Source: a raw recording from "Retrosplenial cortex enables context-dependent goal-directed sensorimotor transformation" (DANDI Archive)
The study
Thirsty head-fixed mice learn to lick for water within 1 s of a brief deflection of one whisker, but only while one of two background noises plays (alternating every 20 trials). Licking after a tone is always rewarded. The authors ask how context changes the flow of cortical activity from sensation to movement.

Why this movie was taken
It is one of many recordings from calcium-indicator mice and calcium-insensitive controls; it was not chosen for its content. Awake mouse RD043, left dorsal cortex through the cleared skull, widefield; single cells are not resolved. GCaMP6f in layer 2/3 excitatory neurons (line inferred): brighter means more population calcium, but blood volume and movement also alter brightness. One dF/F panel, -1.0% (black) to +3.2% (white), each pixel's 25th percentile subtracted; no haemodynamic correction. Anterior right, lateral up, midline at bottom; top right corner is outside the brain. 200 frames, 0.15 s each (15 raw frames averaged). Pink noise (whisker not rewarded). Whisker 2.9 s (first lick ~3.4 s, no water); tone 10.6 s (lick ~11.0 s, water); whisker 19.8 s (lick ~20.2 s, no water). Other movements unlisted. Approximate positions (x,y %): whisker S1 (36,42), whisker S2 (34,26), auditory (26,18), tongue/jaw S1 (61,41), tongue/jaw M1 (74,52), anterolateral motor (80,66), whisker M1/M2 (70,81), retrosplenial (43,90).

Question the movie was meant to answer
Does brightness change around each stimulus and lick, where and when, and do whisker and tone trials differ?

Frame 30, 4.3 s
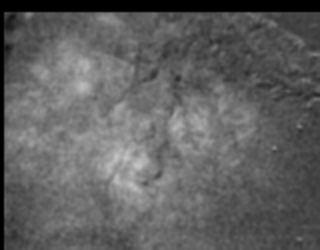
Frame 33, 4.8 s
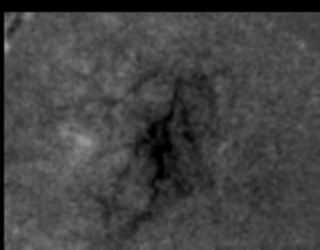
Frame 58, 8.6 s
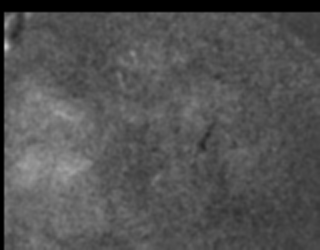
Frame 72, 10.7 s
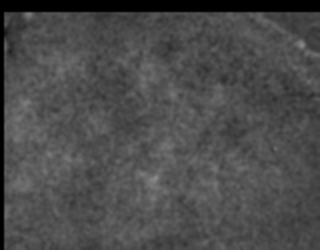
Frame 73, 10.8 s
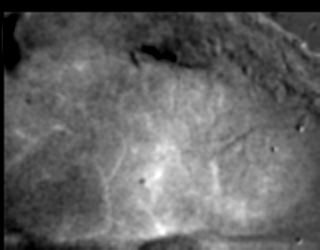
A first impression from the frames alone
A compact limb burst may mark the end of each licking or movement bout rather than the lick. Seen: after the first unrewarded lick, limb cortex peaks at 3.8-4.1 s, once the window edges relax. After the second, the vessel relief has nearly gone by 20.4 s and the burst peaks at 20.7 s. After the rewarded lick, the sustained frontal/limb signal declines from about 11.9 s and a compact focus grows at 12.8-13.1 s. The residual focus at 4.2 s and the focus at 13.2 s lie at almost the same site, whereas the unprompted event at 17.0 s is centred slightly further anterior. Inference: a burst locked to bout offset would explain why it follows unrewarded licks by about 0.5 s but the rewarded lick by about 2 s. Candidates are the paws being put down, postural release, or rebound excitation. Some shift relief persists until 13.5-13.7 s, so the rewarded case is less clean, and only three bouts are available.

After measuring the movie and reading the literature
Limb cortex brightens as licking movement lets go
In one mouse, a small patch of body-sensing cortex stood out about half a second after each of five lick-related movements relaxed, perhaps because the mouse then shifted its paws or body, but no other mouse showed this consistently.

When this mouse licks, the image shifts slightly and frontal and midline cortex brighten together. When the shift relaxes, a compact patch behind and medial to whisker cortex stands out. By the atlas marks it is limb or trunk cortex.

The tests that would establish the cause cannot be run: there is no paw or trunk video, no last-lick time, and no bout in which length and reward are separated. The test of generality came out against: one of seven bouts in three other GCaMP mice shows a clean repeat.

Within RD043 the timing holds in five of five bouts from two clips. Using image displacement as a stand-in for the bout, local contrast peaks 0.42 +/- 0.17 s after the displacement half-falls, against 1.12 +/- 0.70 s after first lick. After the rewarded bout the patch falls to 0.38% and climbs to 2.88% within 0.6 s. Randomly shifted bout times rarely give as large a local rise (p = 0.0003).

Several measurements weaken this. Raw brightness rises more at bout onset than at bout end; only local contrast favours the end. In the fifth bout the raw peak is at onset, and its lag becomes negative with a looser definition of bout end. Singly, two of five end-locked rises exceed the clip's 90th percentile. Weaker foci also occur outside bouts.

Could processing make it? The 0.15 s averaging limits timing, display clipping blurs the 3.4 s peak, and the missing haemodynamic correction exaggerates contrast after tone bouts. Percentile subtraction is constant per pixel and cannot create timing. Displacement against vessels could make local contrast, but reversed displacement in the calcium-insensitive mouse does not raise contrast at the site (0.13 versus 0.15), whereas in RD043 it does (1.03 versus 0.14 and 0.73 versus 0.10). That is one control mouse.

Around the burst, the brain edge swings past rest in four of five bouts, and again at 17.0 s outside licking. I infer a second movement, such as replacing the paws or settling the trunk. A neural stop signal is possible but less likely; a long activation that becomes compact as its surroundings subside remains a serious rival.

The nearest opened paper reports limb/trunk activity rising before delayed licking; others concern stopping of walking and cerebellar firing at lick-bout end. The source-paper passages searched focus on the first 120 ms after stimuli. What remains new is a post-bout local burst in one mouse, most likely ordinary movement-related activity.

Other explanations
1. One long limb/body activation from bout onset, becoming compact when the surroundings subside, about 15%. For: raw signal rises more at onset; the 3.4 s bout has no trough; the fifth raw peak is at onset. Against: clear trough and re-rise after the tone (0.38 to 2.88%) and at 20.4 s (1.15 to 2.48%), 2 of 5 bouts.
2. Neural end-of-bout signal or rebound without a new movement, about 10%. For: the same dips and re-rises. Against: reverse displacement in 4 of 5, foci outside bouts, no consistent repeat in other mice.
3. Motion artefact, about 7%. For: reversed displacement correlates with focal contrast (r 0.43 and 0.30). Against: the same reversal in GFP gives none (r -0.05; one mouse, different skull/vessels), and foci occur without displacement.
4. Haemodynamics alone, about 5%. It does darken the annulus after tone bouts and inflate contrast there. Against: raw disk rises 2.5% in 0.6 s; GFP only falls at the site.
5. Reward omission or delay, about 3%. Rewarded bouts show the focus too.

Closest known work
Nearest opened: PMC8285666 (Esmaeili 2021; passages by keyword): whisker-to-delayed-lick task with widefield calcium; gradual rise before the go cue includes limb/trunk areas. Same region and method; differs in being before licking. What is left as new: the local burst after lick-bout end, in one mouse.
PMC10120783 (preprint; opened by passages): widefield calcium at locomotion stopping; elevated anterior M2 after spontaneous stopping. Same idea, different action and site.
PMC9075950 (Gaffield 2022; opened by passages): Purkinje firing aligned to last lick, ramping before termination. Same event, different structure and timing.
PMC10097678 (abstract only): forelimb proprioceptive cortex mapped by widefield imaging; makes a limb-movement origin plausible.
PMC13313688 (source; opened by passages).

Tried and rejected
Image-wide frame difference and edge texture as bout markers: too insensitive. Raw band-passed maximum for locating the focus at 3.75-4.05 s: distorted by display clipping. 17.0 s as a different site: rejected, overlaps post-lick foci. Focus exclusive to bout end: rejected (raw rise larger at onset, foci outside bouts). Generality across mice: rejected on these clips.

